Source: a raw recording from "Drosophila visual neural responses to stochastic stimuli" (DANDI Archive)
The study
The authors image neurons of the motion-detection circuit in the optic lobe of living fruit flies by two-photon microscopy during visual stimulation. They alter ion channel expression in single cell types to ask how input timing sets the speed tuning of motion detection. Mi4 is a medulla neuron that inhibits the direction-selective T4 cells.

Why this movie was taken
It is one of many recordings, collected to compare visual responses of Mi4 in control and manipulated flies; this female is a control (Mi4_GC6f, no manipulation listed). The single panel shows GCaMP6f in Mi4 neurons, brighter when calcium rises (excitation 930 nm). The clip covers raw frames 7241-8020 of 11577, 4 averaged per frame: 195 frames, about 0.31 s apart, 0 to 59.69 s at the stated 13 Hz (the series header says 3 Hz, taken to be an error). What was shown to the fly during this clip is not stored. Frames appear already motion-corrected, so black margins or jumps may occur; horizontal stripes or uniform flicker are probably stray stimulus light. Contrast is fixed, with 1 px smoothing and 2x enlargement. Scale is not recorded; orientation may be rotated or mirrored. The clip was not chosen for content and may be uneventful.

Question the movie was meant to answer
Does Mi4 fluorescence change over time during the session, and if so where, when and how fast?

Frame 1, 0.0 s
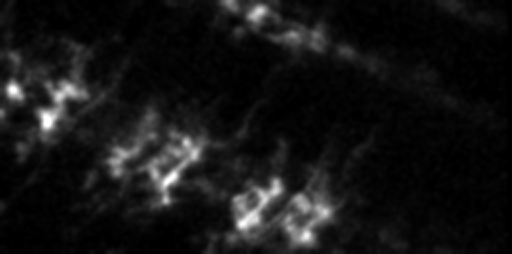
Mi4 neurons are columnar cells of the medulla, roughly one for each point in visual space. From other work, each Mi4 is a GABAergic ON cell: it depolarises to local brightening, with a slow, sustained response, and has arbors in the distal medulla and again in the proximal layers, where it contacts T4 dendrites in layer M10. There its inhibition acts on one side of the T4 receptive field, so how long it lasts helps decide which direction and speed of motion T4 passes on. The study alters ion channels to change that timing; this control fly shows the normal behaviour of Mi4.

The section catches a row of separate, knotted arbors, repeating as expected for columns, and a second, narrower band of terminals, with thin neurites running through the space between. These are probably the two arbor tiers, though which is distal cannot be told from this frame. GCaMP6f is brightest in swellings and branches within the arbors and faint in the connecting neurites, which probably reflects more indicator-filled membrane and cytoplasm there as much as higher calcium. Neighbouring arbors differ in brightness, but expression and focal depth could explain that. One frame gives no baseline, so whether any cell is responding now is unknown.

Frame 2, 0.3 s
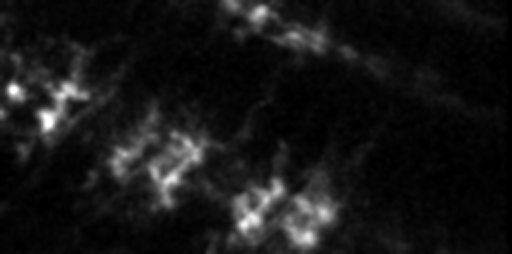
The Mi4 neurons show no clear calcium response over this third of a second. The same arbors and terminals stay bright in both tiers, and no column brightens or fades apart from its neighbours. Fine branches in the middle arbors look softer and slightly dimmer, and the thin neurites fade a little, but the arbors also shift slightly together, so small movements of the brain through the focal plane explain this better than a fall in calcium.

GCaMP6f generally rises within about 0.1 s or so and decays over several tenths of a second, so a strong ON response beginning early in this interval should have started to show. Its absence suggests that these cells are at rest or held at a steady level, which fits their known sustained signalling. Two frames cannot separate those states, nor rule out small changes.

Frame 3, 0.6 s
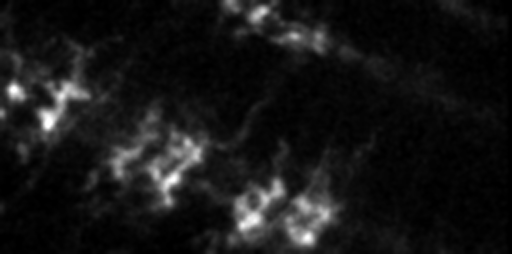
The Mi4 neurons still show no column-wide calcium response, and the changes within arbors fit the brain moving slightly through the focal plane. In the middle arbor, one upper branch fades while the node at its lower end brightens a little, and the neighbouring arbor now resolves into a ring of swellings around a dark centre. Opposite changes a few branches apart are hard to explain by a visually driven depolarisation, which should spread through such a small, probably electrically compact arbor, although local calcium differences cannot be excluded.

The same movement brings a thin neurite into view as a nearly continuous thread from beside the middle arbor toward the second tier. This supports the idea that the two bands are arbors of the same columnar cells, joined by fine processes that carry the signal between medulla layers, though the thread cannot be followed all the way to a terminal. The terminals hold nearly steady, so there is no sign of changing Mi4 output.

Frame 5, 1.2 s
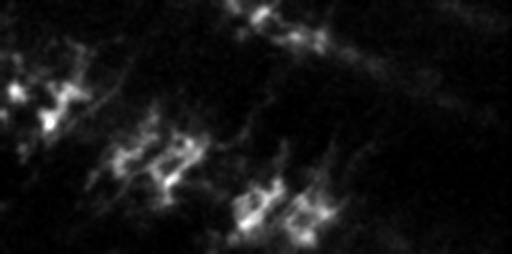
Mi4 calcium still shows no column-wide rise or fall; the section instead passes through a slightly different depth of the same columns. The thin neurite beside the end arbor, already present at 0.0 s and broken up at 0.6 s, is crisp again by 0.9 s and persists, running toward the second tier, while the thread beside the middle arbor breaks into faint pieces. Calcium entry would be expected to brighten the attached arbors as well, yet their bright nodes hold nearly steady, and one neurite sharpens as another fades, so brain movement is the better explanation.

By 1.2 s a second fine process leaves the middle arbor on the side away from the other tier. Mi4 cell bodies lie beyond the distal medulla, so this could be a fibre leading toward a soma, which would make this row the distal arbors. That is a guess: the process reaches no cell body here and could be a side branch. The second tier also stays roughly constant, giving no evidence of altered Mi4 signalling.

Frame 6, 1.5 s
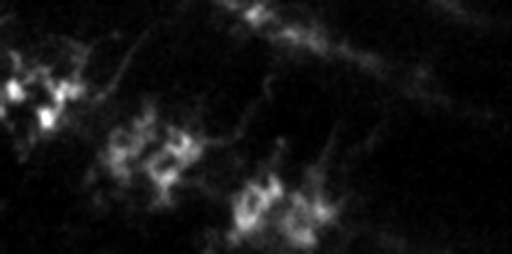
Mi4 calcium still shows no column-wide response, as the brain makes its largest movement through the focal plane so far. The middle arbors exchange sharp branches for softer loops, and the process leaving the far side of the middle arbor drops out of view, so whether it led to a soma stays untested. Meanwhile the neurite beside the end arbor sharpens and can be followed farther toward the second tier, strengthening the case that such fibres join the two tiers.

In the end arbor, a faint arch of branches now runs between the bright swellings around a dark centre, much like the loops in neighbouring columns. The dark space probably holds unlabelled processes of other columnar neurons. The swellings stay bright while the branch between two of them thins, a mismatch better explained by depth than by calcium. The second tier gives no clear sign of changed Mi4 activity.

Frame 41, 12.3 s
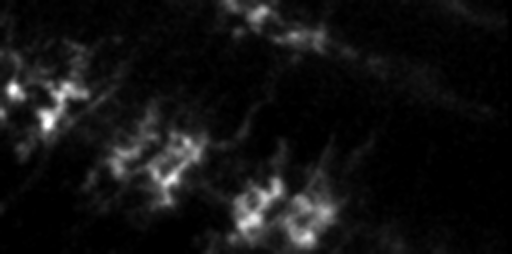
Mi4 terminals go through a slow calcium rise and fall in these eleven seconds. The second tier brightens gradually from about 4 s, is highest from 7 to 10 s, roughly a fifth above its level at 2 to 4 s, and is back down by 12 s; its thinner stretch gains more than a third. Several separate swellings rise together with little change of shape, and the middle arbor nearer the end arbor does the opposite, dimming by about a tenth around 6 to 8 s and partly recovering by 10 s, while the neighbouring middle arbor stays nearly level. A depth shift should have altered that arbor too, so a graded calcium response is more likely. A lasting brightening in the view of some columns, with the reverse in others, would suit Mi4's known sustained ON signalling, but the stimulus is unknown.

The brain also keeps flicking briefly through the focal plane, probably driven by muscle or fluid pumping. The middle arbors alternate between soft loops and crisp branches, and near 11.4 s they again look much as at 1.5 s. These flickers last about one frame, unlike the seconds-long swell.

The curved neurite beside the middle arbor reaches the border of the second tier at 3.4 s, supporting cells that span both tiers. A straight neurite passes the end arbor and seems to continue away from the second tier, modestly supporting this row as the distal tier, but no soma is visible.

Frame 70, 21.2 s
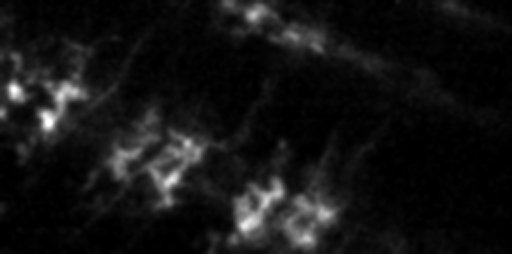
Mi4 terminals give a second slow calcium swell. The second tier rises from about 14 s, stays high from 16 to 19 s, about 30% above its level near 12 to 13 s, and has come down by 21.2 s; its thinner stretch nearly doubles. The peak comes some 9 to 10 s after the first. The middle arbor nearer the end arbor again runs the other way, dimmest near 18.5 s and bright again by 20 to 21 s. Repetition with the same opposite timing argues for a driven response, probably to a visual stimulus that reaches or favours different columns in turn. For a cell with Mi4's known low-pass, sustained ON behaviour (PMC7069908), a plateau of a few seconds would be a natural answer to lasting brightening. Spontaneous activity cannot be excluded.

Faster changes still come from tissue movement: around 20.9 s the middle arbors soften and dim while the end arbor's swellings stay bright, and much of their crisp branching returns a third of a second later.

The neurite beside the end arbor now bends and can again be followed far toward the second tier, adding support for a link between tiers. On the opposite side of the middle arbor, a fine fibre runs away from both tiers. Its repeated appearance modestly favours a path toward cell bodies, and so this row being distal, but it still reaches no visible soma.

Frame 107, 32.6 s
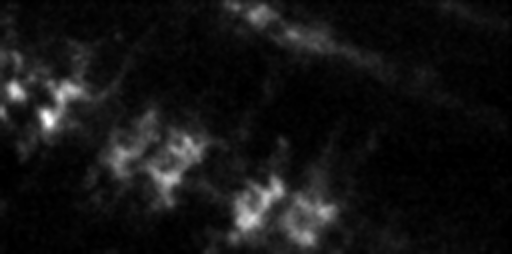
Mi4 terminals swell a third time, so the calcium signal is now clearly recurring, about every 9 to 10 s. The second tier is raised from about 24.5 to 28 s, with its peak near 26 to 27 s, and falls by about a fifth by 32 s. The middle arbor nearer the end arbor is bright from 21 to 24 s, dims by about a tenth by 27 to 28 s, and recovers by 32 s, again out of step with the terminals. Such a steady alternation between groups fits a repeating visual stimulus that drives their columns at different times, probably with Mi4's slow response spreading each rise over seconds. A single shared change in excitation light or focus should not produce opposite signs.

The sudden softening at 32.6 s is different. The middle arbors dim and their neurites break up, but they were crisp less than a second earlier while the end arbor's swellings stayed bright, so movement through the focal plane explains this better than inhibition.

Around 32.0 s, a curved neurite runs from beside the middle arbor almost to the second tier, strengthening the idea that single Mi4 cells span both bands, although its final contact is unresolved. At the same depth, a faint process bridges the gap to the neighbouring arbor. It is brighter around 26 to 28 s, as the terminals peak, than at 22 to 24 s, so it probably belongs to a responding Mi4 cell; it could be a side branch or a passing fibre.

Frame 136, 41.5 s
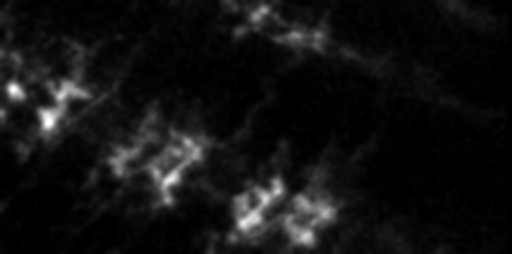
Mi4 terminals rise and fall once more. The second tier is raised from about 35 to 39.5 s, some 16% above its level at 32 to 33 s, and by 41.5 s has dropped by about a fifth. The middle arbor nearer the end arbor is dimmest between 36 and 38.5 s and recovers as the terminals fade. This fourth cycle keeps the roughly 10 s spacing and the opposite timing, so a repeating drive, probably visual, remains the best reading, and the Mi4 inhibition delivered by these terminals would be expected to wax and wane with it.

One node at the lower end of the other middle arbor brightens between 40.0 and 40.6 s. At the same time its branches sharpen, fine neurites appear and the second tier resolves from a blurred band into separate swellings, while the end arbor's swellings stay bright. Depth therefore explains most of this, although a local calcium rise in that node cannot be excluded.

Around 40.3 s the curved neurite beside this arbor runs nearly to the second tier, and its near end bends toward the arbor's edge through a faint short segment. That is good evidence that one Mi4 cell supplies both tiers, though neither junction is fully resolved. The fibre passing the end arbor also continues farther away from the second tier, modestly supporting a route to cell bodies.

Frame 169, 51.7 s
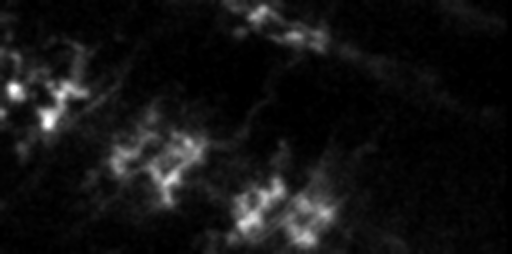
Mi4 terminals complete a fifth slow calcium cycle. The second tier is raised from about 44 to 48 s, a quarter above its level at 41 to 43 s, and then sinks by almost 30% to its lowest level so far at 51.7 s. The middle arbor nearer the end arbor is bright around 42 to 44 s, dim near 47 to 49 s, and bright again by 51 s. Its opposite timing continues to argue against a change of focus or illumination shared by the whole tissue, and fits groups of columns driven in turn. The rises are gradual, taking several seconds, as expected of a slow, sustained Mi4 signal, although the unknown stimulus could set that pace.

The node at the lower end of the other middle arbor, where I could not exclude a local calcium rise, now looks like a depth effect. It dims at 50.5 s and, more mildly, at 51.7 s, each time as its arbor's branches soften, and is bright in between when they sharpen. A calcium signal would have no obvious reason to follow focus.

The curved neurite can again be traced, faintly, from the middle arbor's edge to the border of the second tier. This supports one Mi4 cell spanning both bands, although the contacts at each end remain unresolved. A straight fibre between the two arbors farther along the row probably takes a parallel path.

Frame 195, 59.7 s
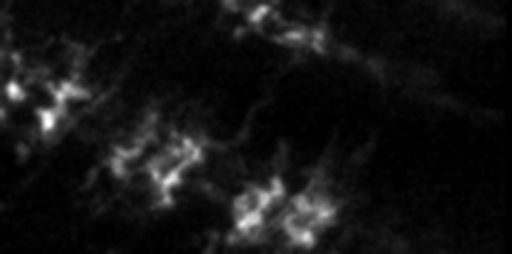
Mi4 terminals recover from their lowest calcium level and swell a sixth time, so the slow cycle lasts throughout the minute. The second tier climbs by about a quarter between 52 and 56 s and then stays near that level, less sharply peaked than before. The middle arbor nearer the end arbor, bright until about 54 s, dims by about a tenth by 57 s, again out of step. Much of the row is also several percent dimmer than at the start, probably bleaching or slow drift rather than a loss of drive.

At 58.5 s the other middle arbor's lower node dims as its branches blur, then recovers with them by 58.8 s, while the end arbor's swellings stay bright. This repeats the link between brightness and focus, supporting a depth effect.

The curved neurite again meets the middle arbor's edge through a faint segment, clearest at 58.2 s, so its attachment there is now fairly convincing; its far end still fades near the second tier. Beaded fragments between this arbor and the next reappear from 59.1 s, probably a side branch or passing fibre.

The repeating swells fit Mi4 cells answering a cyclic visual stimulus, with different columns active at different times. Without the stimulus record, neither the stimulus nor the response delay can be identified, and faster responses could be hidden by movement.

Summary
Mi4 cells are columnar neurons of the medulla. In other work they respond to local brightening with slow, sustained signals (PMC7069908) and contact one side of the T4 dendrite (PMC5435463), where their GABA helps set direction and speed tuning. Here GCaMP6f fills a row of knotted arbors and a second band of terminals, probably the two tiers of the same cells. The terminals show six slow calcium swells in the minute, highest near 8, 18, 27, 36 to 39, 46 to 48 and from 56 s, about one every 10 s. The middle arbor nearer the end arbor rises and falls in the opposite phase, while its neighbours stay nearly level. Superimposed on this, the brain flicks briefly through the focal plane: middle arbors dim as their branches blur and recover as these sharpen (20.9, 32.6, 50.5 and 58.5 s). A curved neurite, clearest at 3.4, 32.0, 40.3, 51.7 and 58.2 s, runs from the other middle arbor nearly to the second tier, so one Mi4 cell probably spans both.

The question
Yes, Mi4 fluorescence changes, at two speeds. The slow change is mainly in the second tier: each swell rises by about 15 to 30% over several seconds, stays high for roughly 3 to 5 s in the first five, and falls over the next few seconds. The band's thinner stretch changes most, by about 25 to 100%. One middle arbor falls by about 5 to 12% as the terminals rise. Frames matched for focus show the same contrast with almost unchanged shapes, and opposite signs rule out stray light or one shared brightness change, so calcium is the likely cause. Other control flies also show slow cycles of about 10 s, one of them very regularly, which favours a repeating stimulus. The fast change is a dimming of the other middle arbor's lower node, usually for one frame (about 0.3 s), with blurring; that is movement. Most of the row also fades by roughly 5 to 15% over the minute, probably bleaching or slow drift. Without the stimulus record, response delay and preferred contrast cannot be given.

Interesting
1. The terminals and one middle arbor alternate rather than rise together. Their columns may view different places, so that a slow or alternating stimulus reaches them at different times; opposite response signs are possible but less likely. I am confident of the alternation, less of the cause. Aligning the trace to the stimulus log and mapping each column's receptive field would decide.

2. A faint process between the middle arbor and its neighbour brightens in step with the terminals in most cycles, so it probably belongs to a responding Mi4 cell. If it is a side branch, one cell may sample beyond its own column. Confidence is low, since it may be a passing fibre. Single-cell labelling or the connectome could settle it.

3. The node's brief dips recur near multiples of 1.6 s, and one of the end arbor's swellings brightens as the node dims, as if tissue rocked through focus. This could be a muscle or fluid pump, or a faster rhythm aliased by averaging. I am confident of the movement, less of its source. Unaveraged frames with a calcium-insensitive red label would test it.

